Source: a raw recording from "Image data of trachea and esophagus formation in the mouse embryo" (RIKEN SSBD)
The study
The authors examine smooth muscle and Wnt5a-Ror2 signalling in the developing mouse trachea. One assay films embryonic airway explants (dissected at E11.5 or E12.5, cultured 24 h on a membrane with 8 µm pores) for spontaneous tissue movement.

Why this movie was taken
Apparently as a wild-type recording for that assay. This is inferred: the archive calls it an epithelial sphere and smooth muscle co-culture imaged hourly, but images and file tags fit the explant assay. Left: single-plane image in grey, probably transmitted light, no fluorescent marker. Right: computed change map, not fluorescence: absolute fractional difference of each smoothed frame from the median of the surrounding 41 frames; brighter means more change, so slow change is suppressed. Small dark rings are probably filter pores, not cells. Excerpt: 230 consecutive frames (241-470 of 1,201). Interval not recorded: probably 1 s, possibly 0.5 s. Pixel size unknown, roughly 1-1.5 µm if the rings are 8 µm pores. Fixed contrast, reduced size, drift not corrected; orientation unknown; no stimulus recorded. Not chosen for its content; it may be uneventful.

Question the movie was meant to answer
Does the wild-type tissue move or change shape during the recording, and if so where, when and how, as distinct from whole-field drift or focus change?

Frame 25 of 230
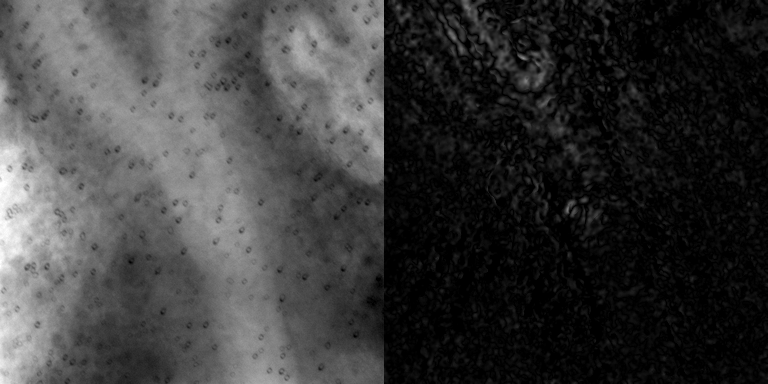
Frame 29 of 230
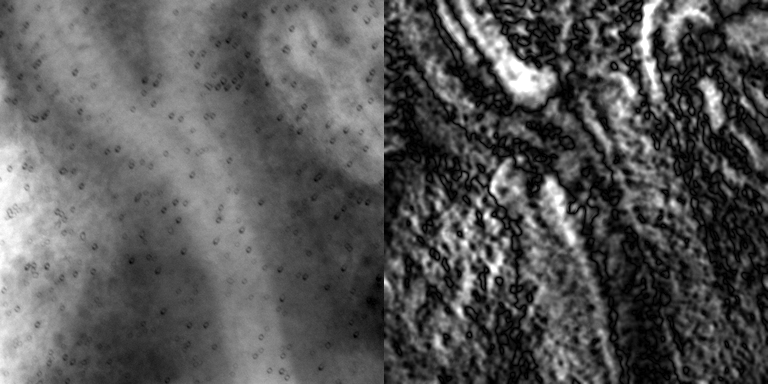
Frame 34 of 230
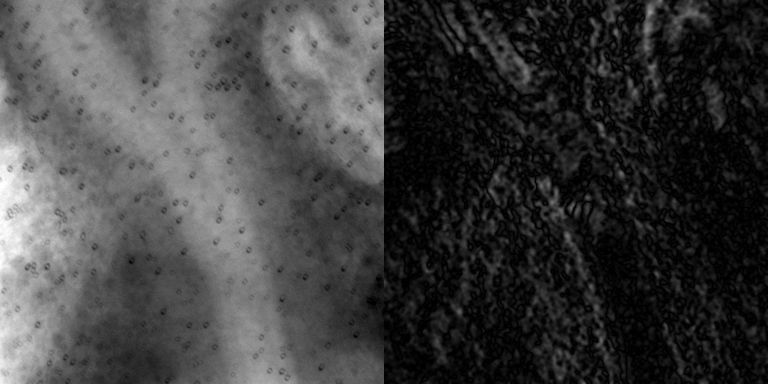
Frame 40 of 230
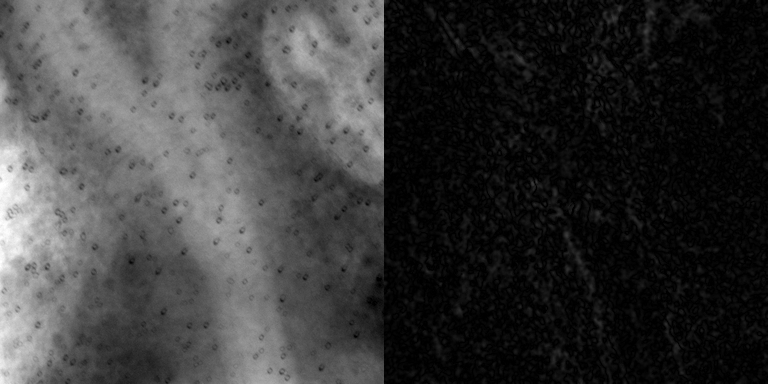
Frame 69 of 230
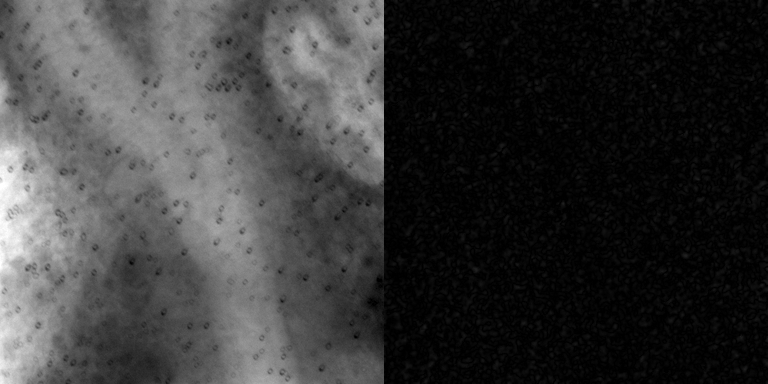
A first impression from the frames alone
Closure is almost simultaneous, but release is staggered from fork to stem. Seen: the walls close together within about two frames (25-27, 113-115, 199-201). The arm and notch then lose half their displacement about 5 frames after onset, the upper stem 1.5-3.5 frames later and the lower stem later still. The order holds in all three cycles. Inference: a trigger that spreads fast cannot set this delay, so the regions probably differ in how long the muscle stays active, in wall recoil, or in luminal refilling. A release that travels away from the branch point could move fluid in one direction even when closure does not look like a peristaltic wave. No flow is visible.

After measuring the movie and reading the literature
Embryonic airway squeezes together but lets go unevenly
In one film of a mouse embryonic explant, thought to be airway, most of the tissue squeezes within about two frames, but in all three squeezes the measured stem sites let go about 1.3 to 2.4 frames after the notch of the fork, for reasons the film cannot settle.

The cause cannot be tested here: this is one explant, with no muscle, calcium, pressure or flow signal. What can be counted is timing. The tissue, thought to be embryonic mouse airway, squeezes three times, from frames 25, 113 and 199.

In all three squeezes, seven stem and right-wall sites lose half their displacement 1.27-2.61 frames after the notch (21 of 21 measurements), while four arm sites stay within -0.43 to 0.64 (12 of 12). Closure differs by only 0.07-0.65 frame at those seven sites. So the first reader's uneven release is there.

Could processing have made it? I used only the grey panel, not the computed change map, so the 41-frame median plays no part. A synthetic movie in which all sites share one time course, put through the same projection and averaging, gave offsets of -0.61 to +0.27 frame, mostly opposite to the real lags. Drift correction, masking and gamma do not create the order. Closure takes about two frames, so sub-frame closure lags rest on interpolation. The excerpt could have missed squeezes in which the order differs; the other 971 frames were not available.

Several measurements go against a simple fork-to-stem story. The lag does not grow beyond mid-stem in two of three squeezes. The right wall top, level with the fork, is among the latest sites. Tissue outside the airway is late too, in 9 of 9 measurements. Steady propagation and one-way pumping are therefore not supported; a published model argues for zero net flow over a cycle when distal ends are closed.

My first reading was that stem muscle stays active longer. The stem does stay above 80% of its peak 0.4-1.2 frames longer than the notch, in 15 of 15 measurements, but it also decays more slowly, in 15 of 15. A linear passive follower of the notch fits poorly. A passive follower that is pulled quickly and recovers slowly, or one with a power-law response, fits most of the data, though above noise and with an extra parameter. I now put passive slow recovery slightly ahead (45%) of longer muscle activity (35%); neither is shown.

The nearest paper opened, PMC4493131, already describes peristalsis with slower elastic return. The source paper, PMC6053463, reports tracheal peristalsis and contraction time but no site order in the passages read. What remains as new is the site-by-site order in this explant: modest, repeatable within the excerpt, unexplained. Faster filming with a calcium reporter, repeated with an opened lumen, would separate the two accounts.

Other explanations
1. Muscle active longer in the stem and right wall than in arm and notch (about 35%). For: time above 80% of peak is 3.75-4.57 frames at L1-L5 against 3.27-3.40 in the notch, 15 of 15; a linear causal follower misses L3/L4 (closure/release lag 0.8/1.7 predicted, 0.33/2.1 measured). Against: the longer hold is only 0.4-1.2 frames and the synthetic control differs between sites by about 0.2-0.3 (up to 0.6 across all sites); decay is slower too; tissue outside the airway also holds longer (3.51-4.04). My earlier statement that decay rates are similar rested on exponential fits and is contradicted by a check.

2. Luminal refilling or pressure (about 10%): untested; no flow visible.

3. Release travelling away from the fork (about 7%). For: order notch, junction, upper stem, mid-stem in 3 of 3. Against: no further delay from L3 to L5 in 2 of 3; right wall top late in 3 of 3.

4. Artefact (about 3%): control offsets are smaller than and mostly opposite to the lags. The synthetic warp is imperfect (peak-map correlation 0.71, amplitude 0.57).

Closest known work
Nearest: PMC4493131 (opened, passages): model of embryonic airway peristalsis; a proximal-to-distal wave, slower return flow driven by elastic energy storage when the wave ceases, and zero net flow over a cycle with closed distal ends. Same: fast squeeze and slower elastic return. What is left as new: only the measured site-by-site order, release lagging by 1.3-2.4 frames in the stem after closure lags of 0.65 frame or less, in one explant.

PMC6053463 (source, opened, passages): same assay; per-trachea contractility and contraction time, no site order in passages read.

PMC11600216 (opened, passages): E13.5 trachea contractions filmed every second for 10 min; amplitude only.

PMC3840017 (opened, passages): states that calcium waves precede airway peristalsis and that pacemaker regions lie in the proximal airway; no regional release timing in passages read.

PMC7176812 (review, opened, passages): cites Jesudason 2005 and Featherstone 2005 for a proximal pacemaker and propagating calcium waves; originals not opened.

PMC6052067 (not opened; abstract opening only): KCNJ13 and tracheal smooth muscle.

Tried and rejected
First pore mask covered 78% of the field; redone. Dense optical flow: noisy, used only for synthetic controls. Edge tracking: first version clipped at 12 px at the notch, second unstable on blurred edges. Free filter fits demanded negative delays for stem sites, so causal ones were run. Linear passive follower: fits poorly at L3/L4 and the right wall. Asymmetric and power-law passive followers: not rejected. 'Longer hold, not slower recoil': withdrawn, both contribute. Steady travelling release: not supported. Eight searches returned no open paper whose title or opening describes regional release order in embryonic airway; paywalled rat studies were not reached.

